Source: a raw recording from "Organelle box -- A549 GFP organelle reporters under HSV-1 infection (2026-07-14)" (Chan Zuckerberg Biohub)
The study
Live A549 human lung adenocarcinoma cells, each well carrying one of six GFP-tagged organelle markers, are left uninfected or given mCherry-tagged herpes simplex virus 1 (HSV-1) at MOI 3 and imaged on a spinning-disk confocal every 3 h. Uninfected wells with this marker were filmed as controls.

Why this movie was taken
It is one of 32 infected fields for this marker (wells C4 and D4), filmed as part of the collection and not chosen for what it shows. Well C4, four panels of one field. Top left: GFP-tagged MAP1LC3B, an autophagosome marker (maximum projection, which may not span the full cell depth). Top right: label-free phase, one plane. Bottom left: viral mCherry, which fills infected cells, one plane. Bottom right: Hoechst (DNA), one plane. Six frames at 0, 3, 6, 9, 12 and 15 h after virus was added; 0.351 µm per pixel. Fluorescence is reduced in size, with gamma 0.7 and fixed contrast; the brightest parts can saturate. Bleaching, drift and focus are uncorrected. Cells can move, divide or detach unseen between frames.

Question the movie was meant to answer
Do the GFP-MAP1LC3B signal, cell shape, nuclear DNA stain and viral mCherry change over 15 h after virus is added, and if so when and in which cells?

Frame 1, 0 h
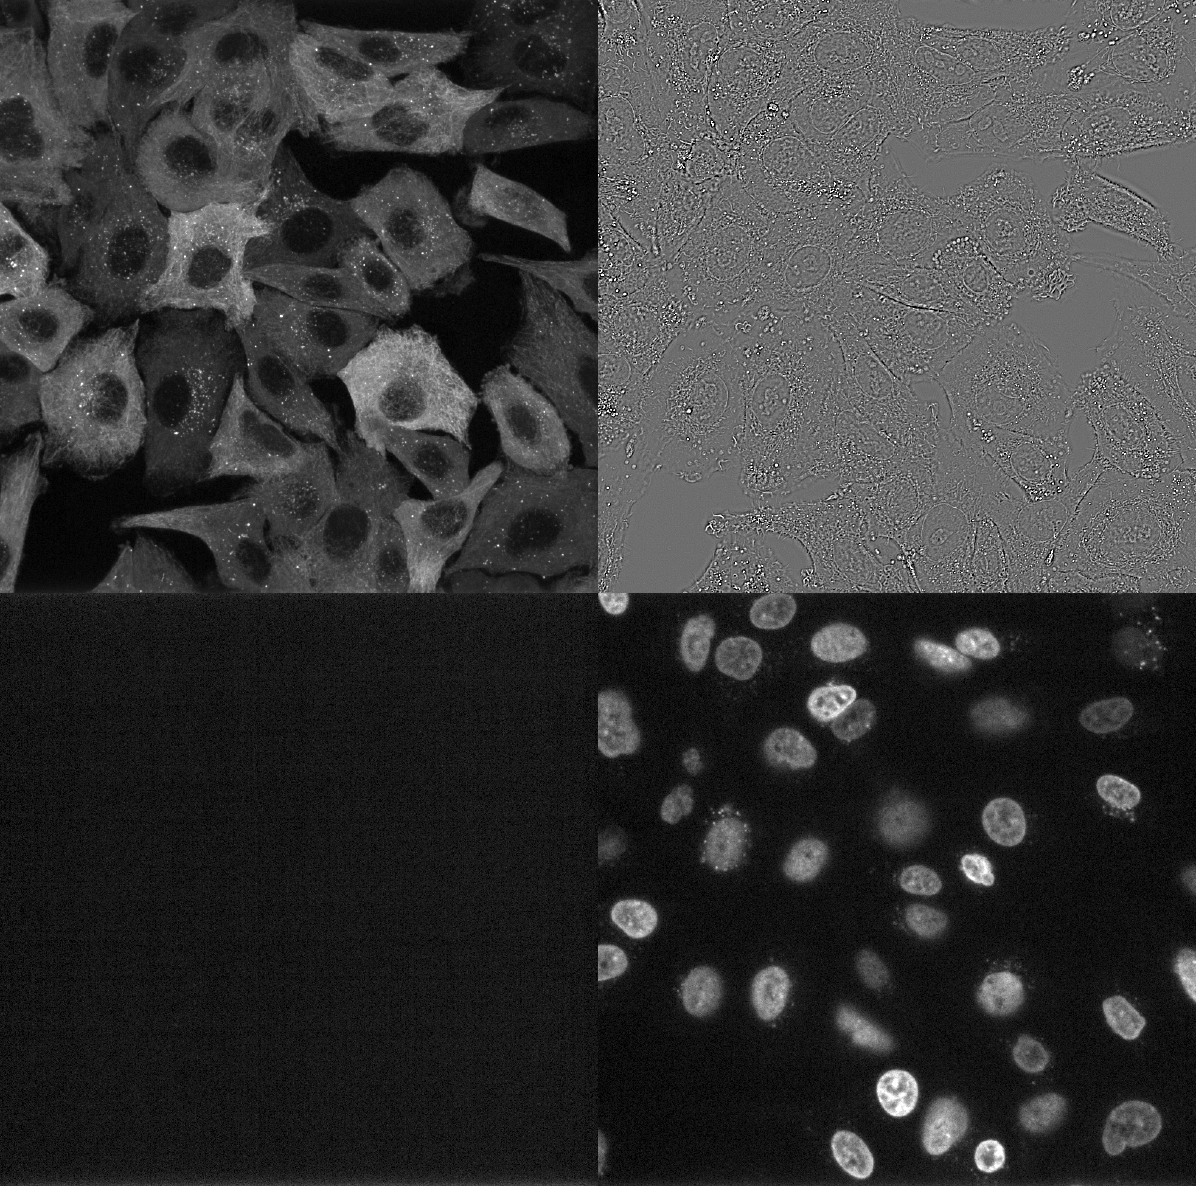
These A549 lung epithelial cells carry GFP-tagged LC3B, which reports autophagy, the pathway that wraps cytoplasm in membrane and delivers it to lysosomes. From other work, soluble LC3B is spread through the cytosol, and lipid-linked LC3B gathers on autophagosomes as puncta. A punctum count reflects both formation and clearance, and acidic lysosomes quench GFP. HSV-1 delivers its genome to the nucleus, where it is transcribed, copied and packaged. In other systems its ICP34.5 protein binds Beclin 1 and restrains autophagy, so LC3B puncta could rise or fall here, while viral mCherry should show which cells express viral genes.

At 0 h the cells show no sign of infection: mCherry is at background everywhere. The cells are flat and spread, with open gaps in the layer, and most nuclei are smooth ovals with textured chromatin and dark, probably nucleolar, areas. LC3B is mostly diffuse in the cytoplasm and lower in nuclei, at levels that differ widely between cells. Many cells already hold puncta, often clustered beside the nucleus, consistent with basal autophagy, though tagged LC3B can also aggregate. The brightest cells show a fibrous texture, perhaps LC3B on microtubules. Hoechst specks around some nuclei may be dye in lysosomes. Each cell's own starting level is therefore the baseline.

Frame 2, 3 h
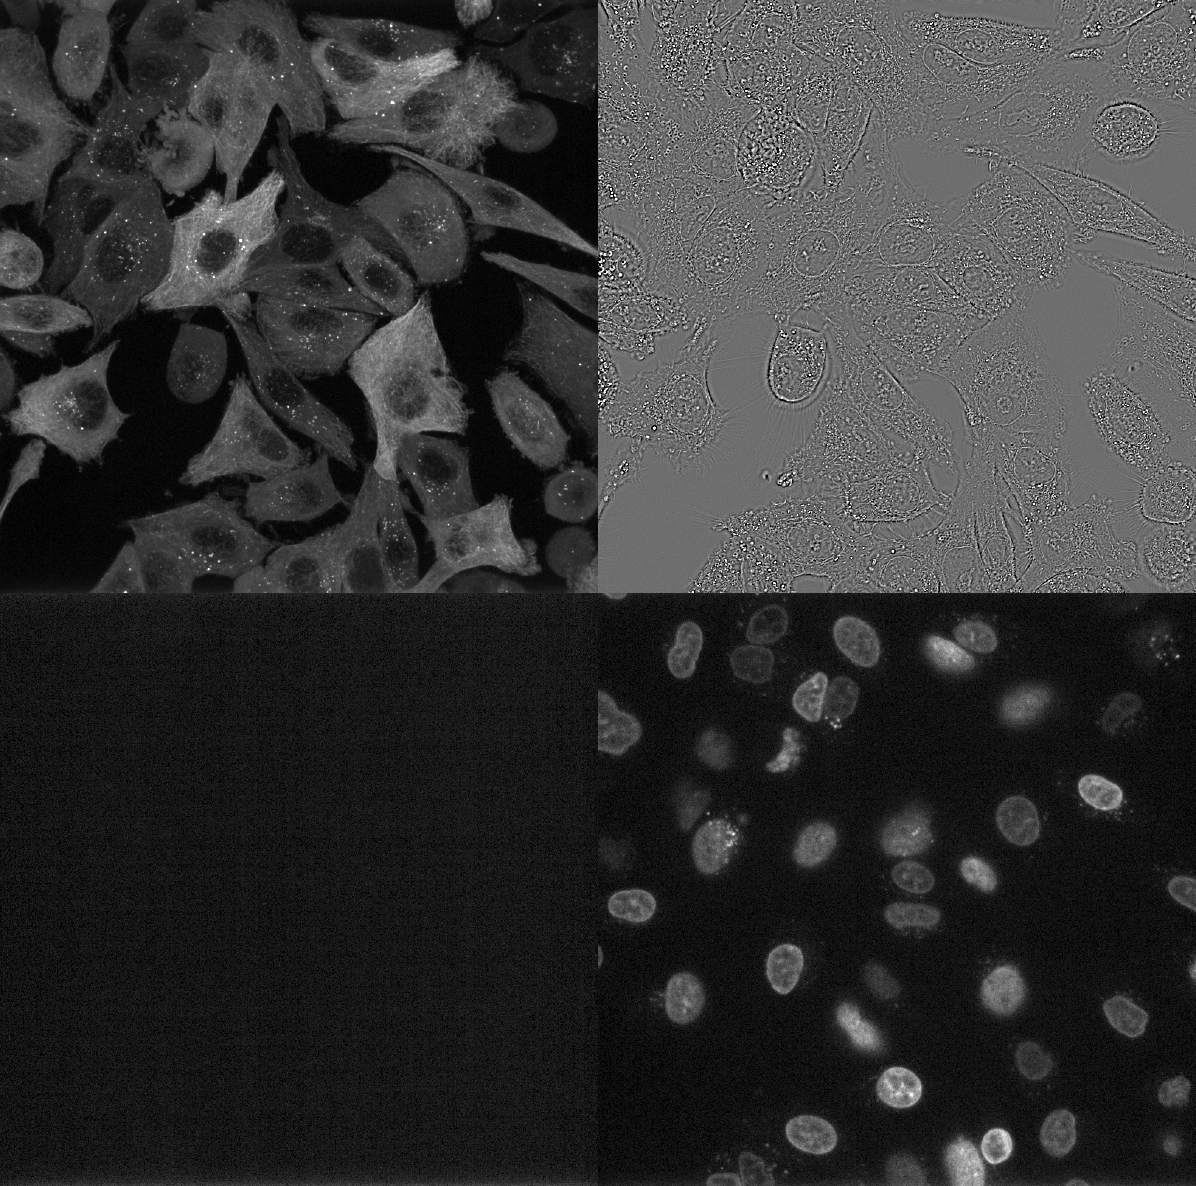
Several cells have loosened their hold on the substrate, while viral mCherry remains at background. The low-LC3B cell that was broad and rich in puncta has contracted into a compact oval, leaving fine, probably retraction, fibres in phase. Another cell beside the upper gap has rounded with its nucleus apparently still intact. Cell cover falls from about 80% to 70% of the field, whereas uninfected cells filmed on the same schedule gain cover, so imaging alone is an unlikely cause. Early infection, or something else in the inoculum, probably weakens adhesion before mCherry becomes detectable.

Cell division probably accounts for some of the rounding. One rounded cell with a ragged edge now holds an irregular, condensed DNA mass, consistent with mitosis, though a dying cell could look similar. Near the lower right, two small round cells occupy the place of one large cell, perhaps its daughters.

LC3B puncta persist across the field without a shared rise or fall, so autophagy shows no clear common response. Many nuclei look smoother with sharper rims. Uninfected nuclei show no such shift by 3 h, so early viral remodelling of chromatin is more likely than focus, though contraction could contribute.

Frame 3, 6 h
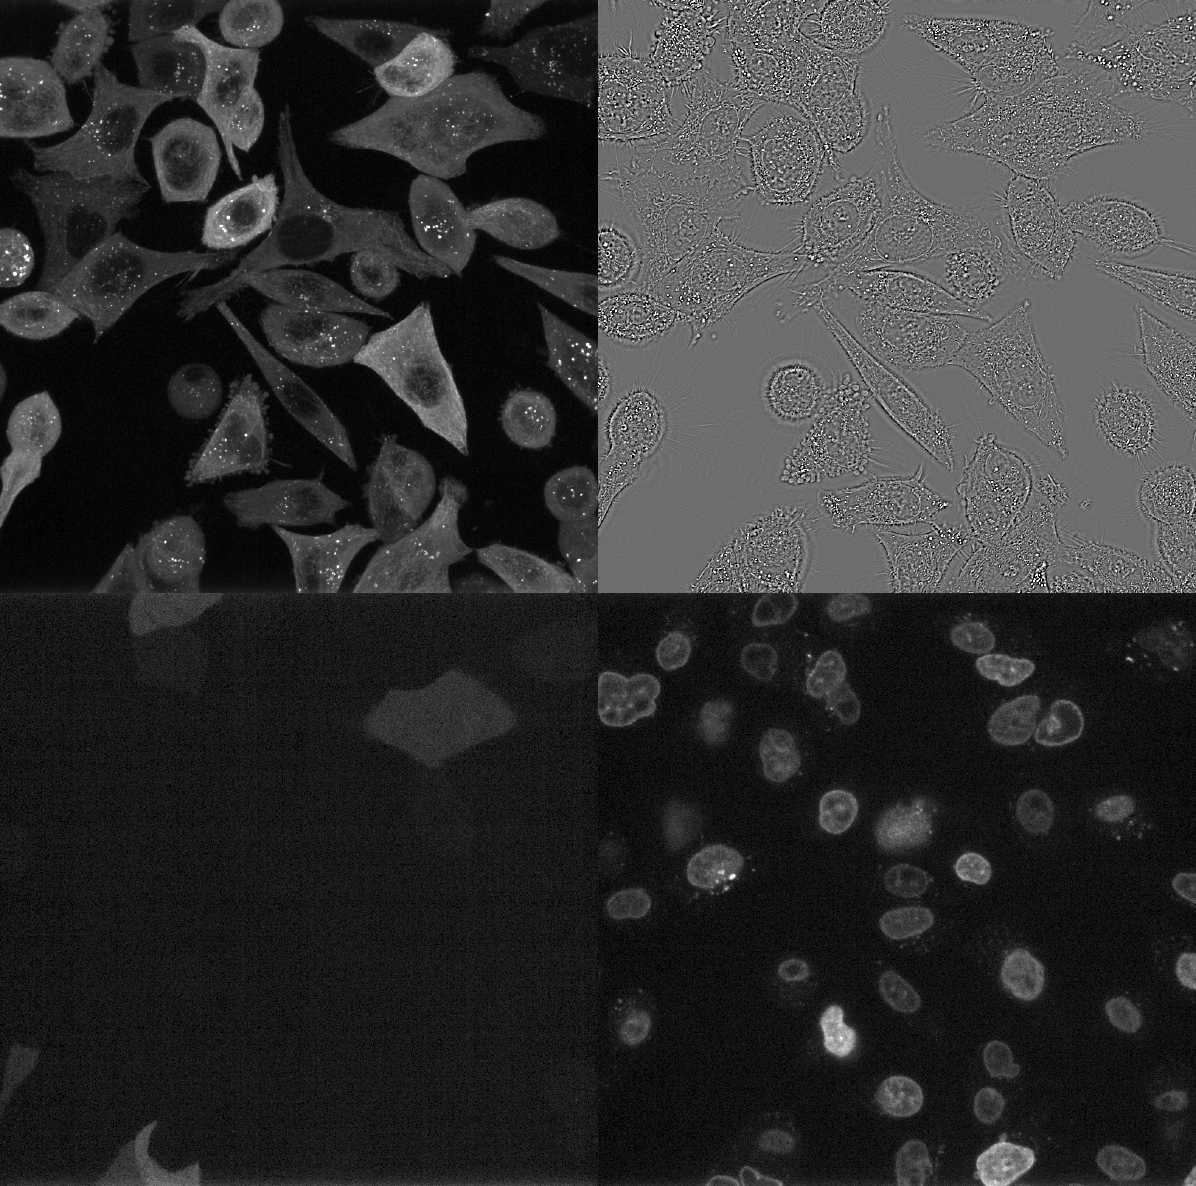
Viral gene expression is now detectable, but in only a handful of cells. mCherry has risen weakly in the broad polygonal cell at the upper right, an elongated cell at the left edge, and cells at the top and bottom, and is just detectable in a few more. The polygonal cell still spreads and keeps its LC3B puncta. Two nuclei lie inside its outline where one was clear at 3 h, and its round neighbour is gone. Its LC3B level is intermediate between those two cells, favouring fusion over division, though overlap is possible and HSV-1 infection rarely fuses cells (PMC5962101).

Contraction is far more widespread than mCherry: many cells have narrowed or rounded, widening the gaps, and one triangular cell is fringed with blebs. Cell cover is down to about half the field while uninfected cells keep spreading, so infection probably loosens adhesion before mCherry is detectable.

LC3B puncta look larger and brighter in several contracted cells. The field's number of bright puncta changes little while its cell area shrinks, so crowding by rounding explains much of this, though autophagosomes may also accumulate. Some nuclei have bright rims and emptier interiors, consistent with viral replication compartments displacing chromatin. The cell with condensed DNA seems to hold a lobed, decondensed nucleus, favouring mitosis over death, although no separate daughter is clear.

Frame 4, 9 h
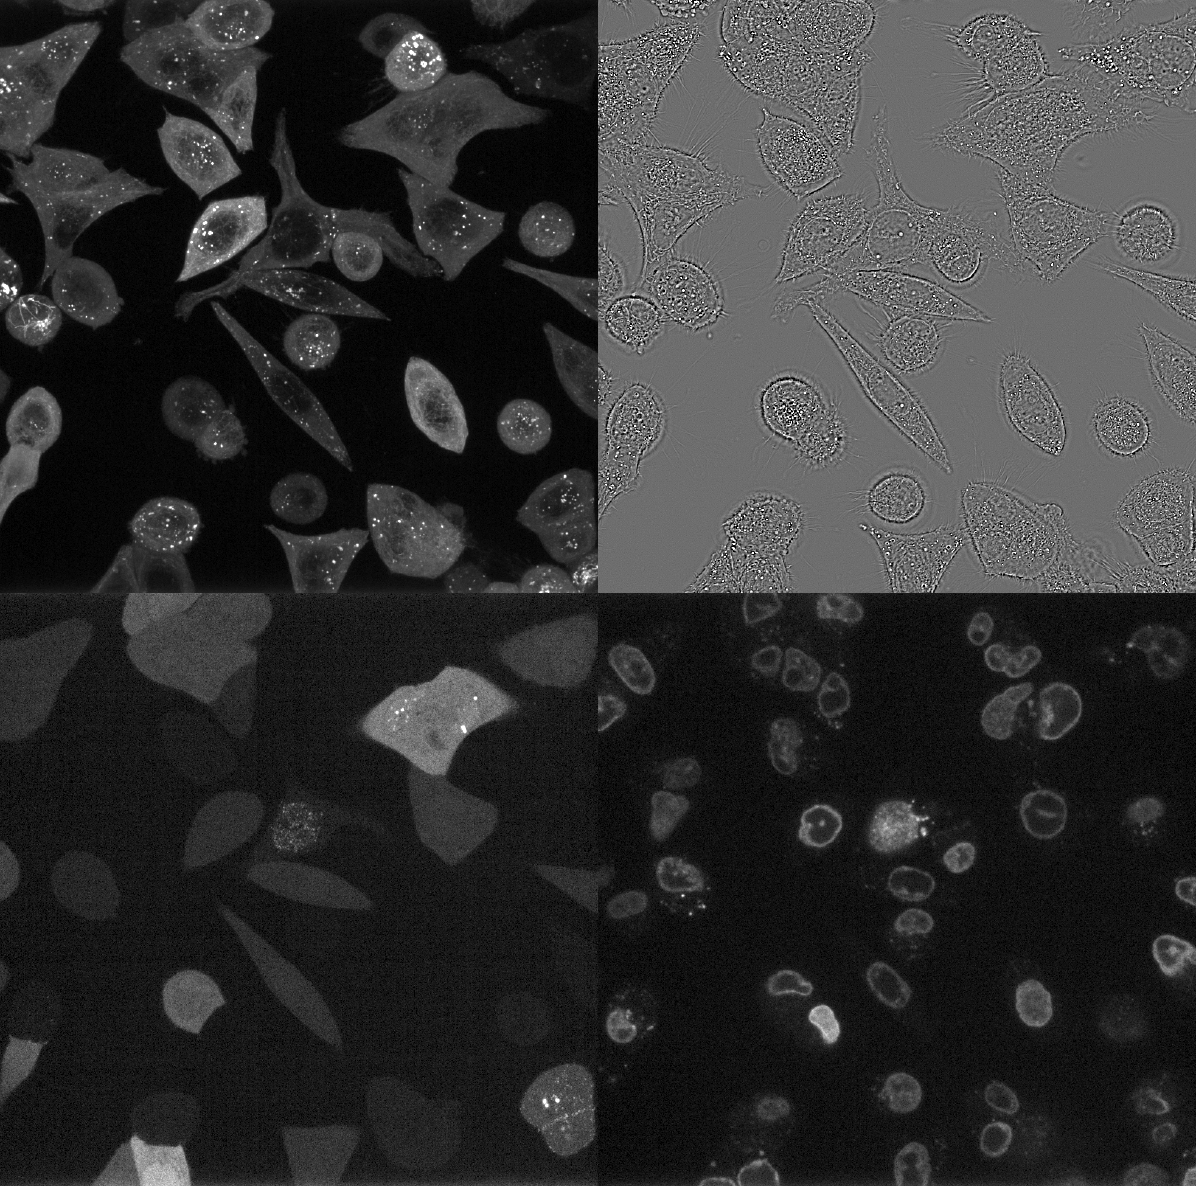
Viral gene expression has spread from a handful of cells to most of the field, at uneven levels, as expected if cells started infection at different times or with different genome doses. mCherry is strongest in a cell at the bottom edge, then in the polygonal cell, which also gains bright mCherry specks, perhaps aggregates or endolysosomes. Specks also appear in a lower-right pair of cells and over the textured nucleus of a central low-LC3B cell.

Shape does not track mCherry. Several spread or spindle cells are positive, while many rounded ones stay dim, though one plane may under-sample them. One low-LC3B cell had contracted by 3 h without mCherry, showed barely a trace at 6 h and is now bright, so rounding can come first. Its blebbing neighbour has contracted around a compact, bright nucleus without clear mCherry; stress or early death could look like this, but the nucleus has not fragmented. The oval cell below the polygonal one has re-spread, so contraction is reversible.

More nuclei, including those of mCherry-positive cells, have chromatin rims and emptier interiors, strengthening the case for replication compartments.

LC3B puncta are coarse in several rounded, mCherry-dim cells, and one holds filaments and clumps; the polygonal cell's remain fine. Formation, blocked clearance or aggregation could each explain this.

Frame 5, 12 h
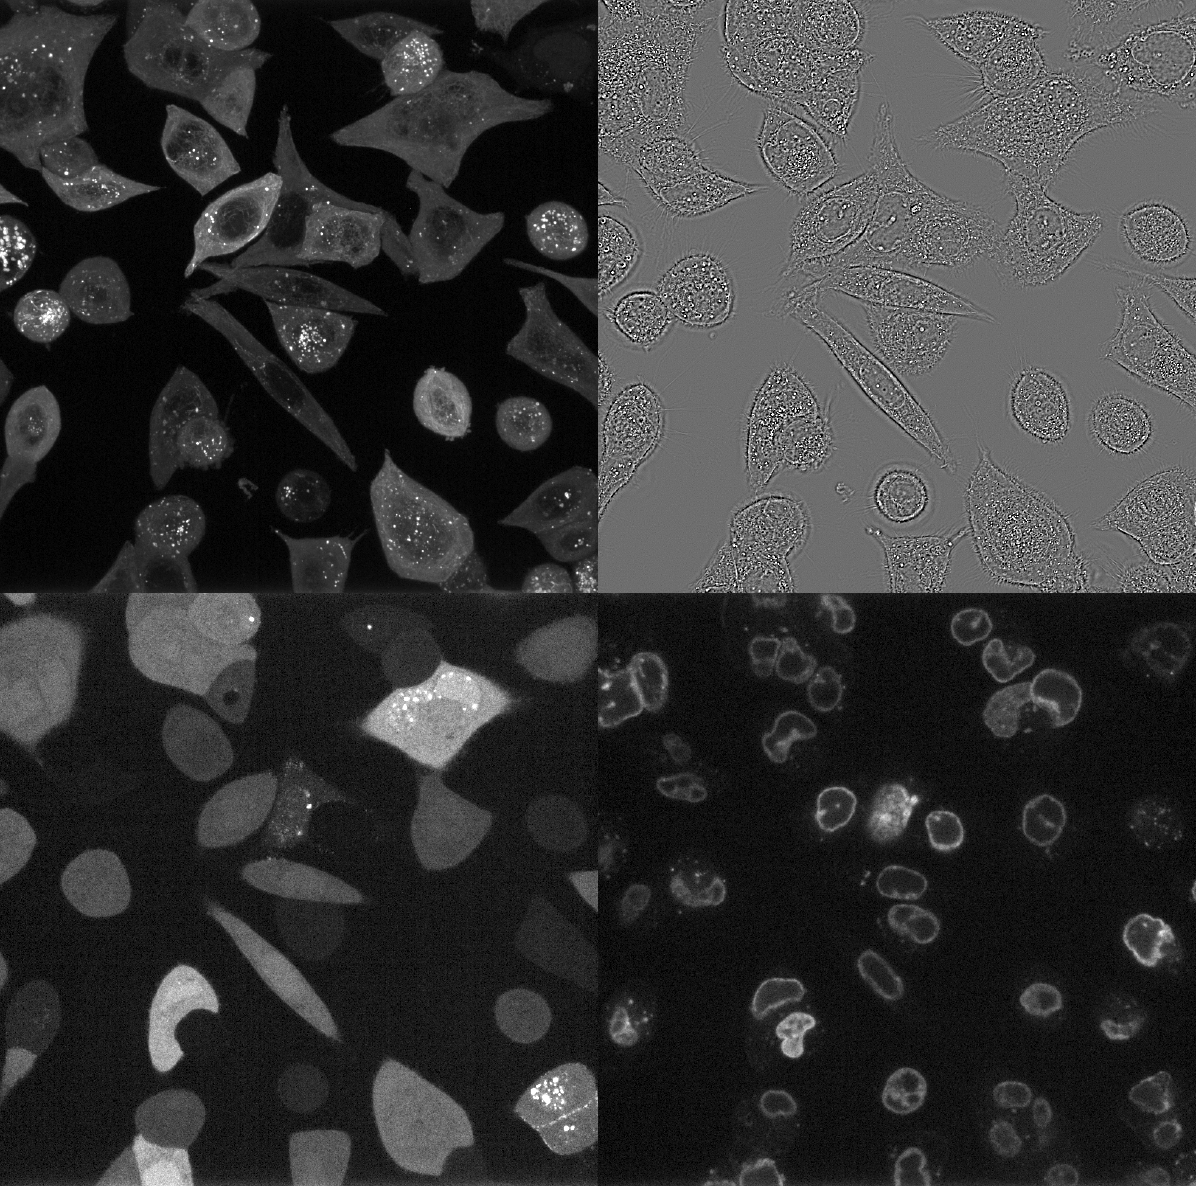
Viral gene expression has deepened in most cells that were already positive and become clear in others, including the large lower cell, whose single outline now contains three rimmed nuclei, perhaps from fusion or overlap. The polygonal cell, the crescent-shaped low-LC3B cell and the bottom-edge cell are now similarly bright. The polygonal cell's specks have enlarged and multiplied, and its rimmed nucleus now holds more mCherry than the surrounding cytoplasm.

Several cells have regained adhesion as mCherry rises, although cell cover of the field has barely recovered. The bright round low-LC3B cell has spread into that crescent around its blebbing neighbour, whose nucleus has enlarged and become lobed. Another central round cell has flattened without mCherry, while the LC3B-bright spindle at the right has contracted without it, so shape still does not report infection.

LC3B puncta have thinned in several positive cells: the punctate signal falls by about 70% since 9 h in the two central spindles and the cell below the polygonal one, while coarse clusters persist in several mCherry-dim cells. Viral restraint of autophagy could explain this, but the large lower cell remains rich in puncta, and faster clearance is possible.

Rimmed, hollow nuclei are now common, including one in the flattened mCherry-dim cell, where replication may precede detectable mCherry or stress may have altered the chromatin.

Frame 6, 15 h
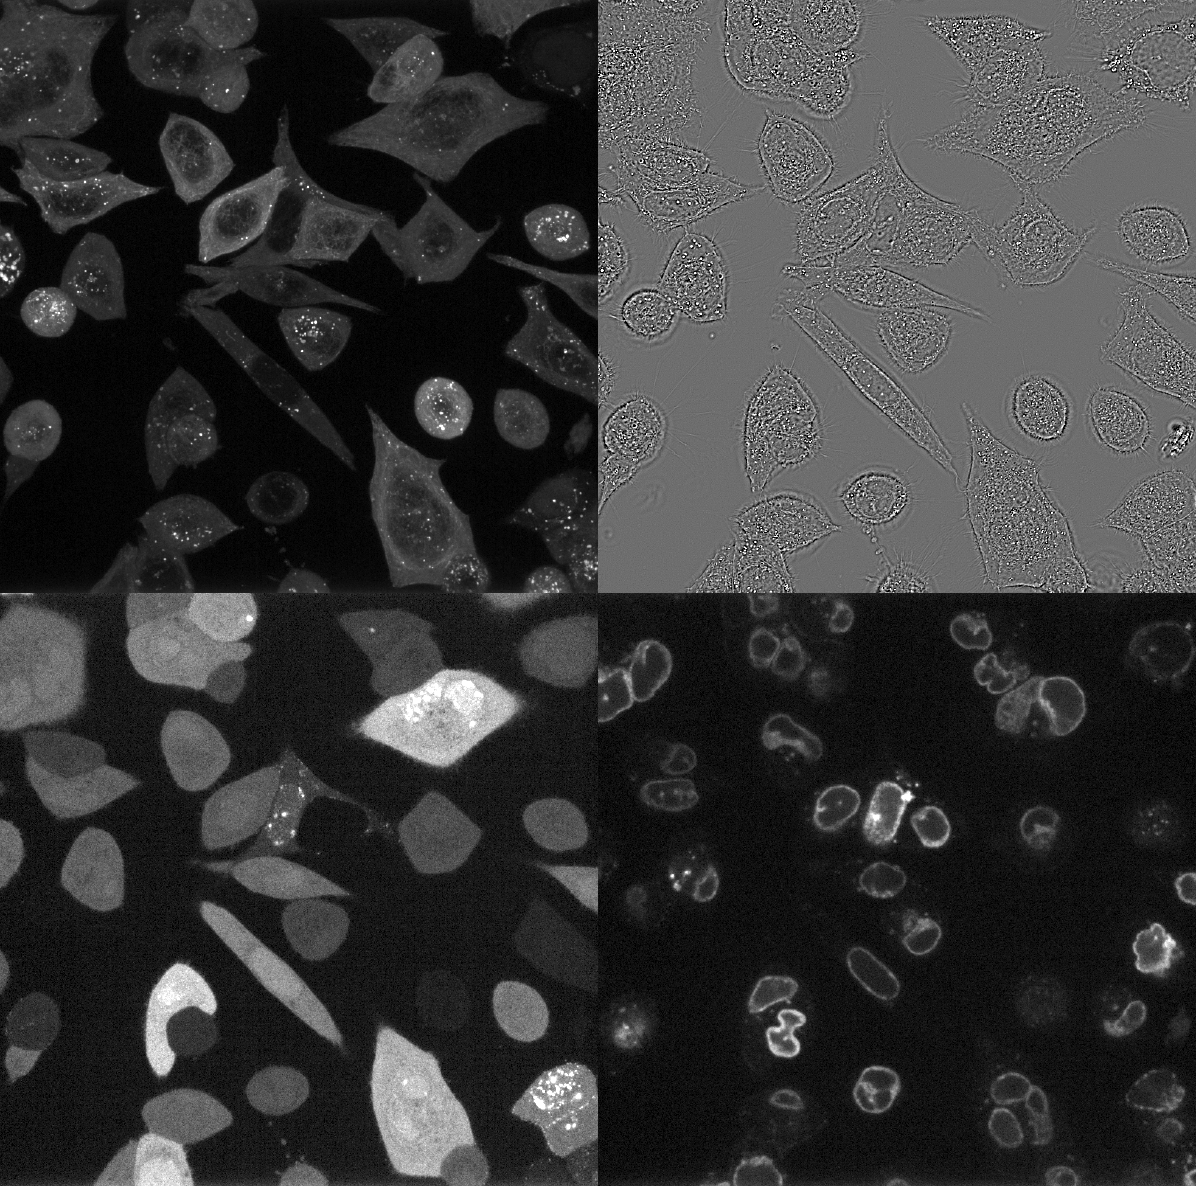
Viral gene expression has now reached most of the cells that lagged, and it continues to deepen in the early ones. The puncta-rich central cell, faint at 12 h, is clearly positive, but the flattened cell beside it stays at background despite its rimmed, hollow nucleus, so its chromatin change cannot yet be tied to viral expression. The crescent's neighbour is weakly positive, and its lobed nucleus has a sharp rim and cleared interior, consistent with infection.

mCherry stands out in the rimmed nucleus of the polygonal cell and, more weakly, in two of the three nuclei inside the large lower cell's outline, probably reflecting nuclear accumulation of the tagged protein. The polygonal cell's second nucleus stays textured and less bright.

Cells have not re-spread as a population, covering about 42% of the field as at 9 h, but most remain attached, so infection has not caused general detachment by 15 h. The contracted LC3B-bright cell remains mCherry-dim.

LC3B puncta have faded in the large lower cell and in the re-spread cell above the polygonal one, but increased in the lower-right cells with mCherry specks. Autophagy therefore has no uniform response, and puncta alone cannot separate formation from clearance.

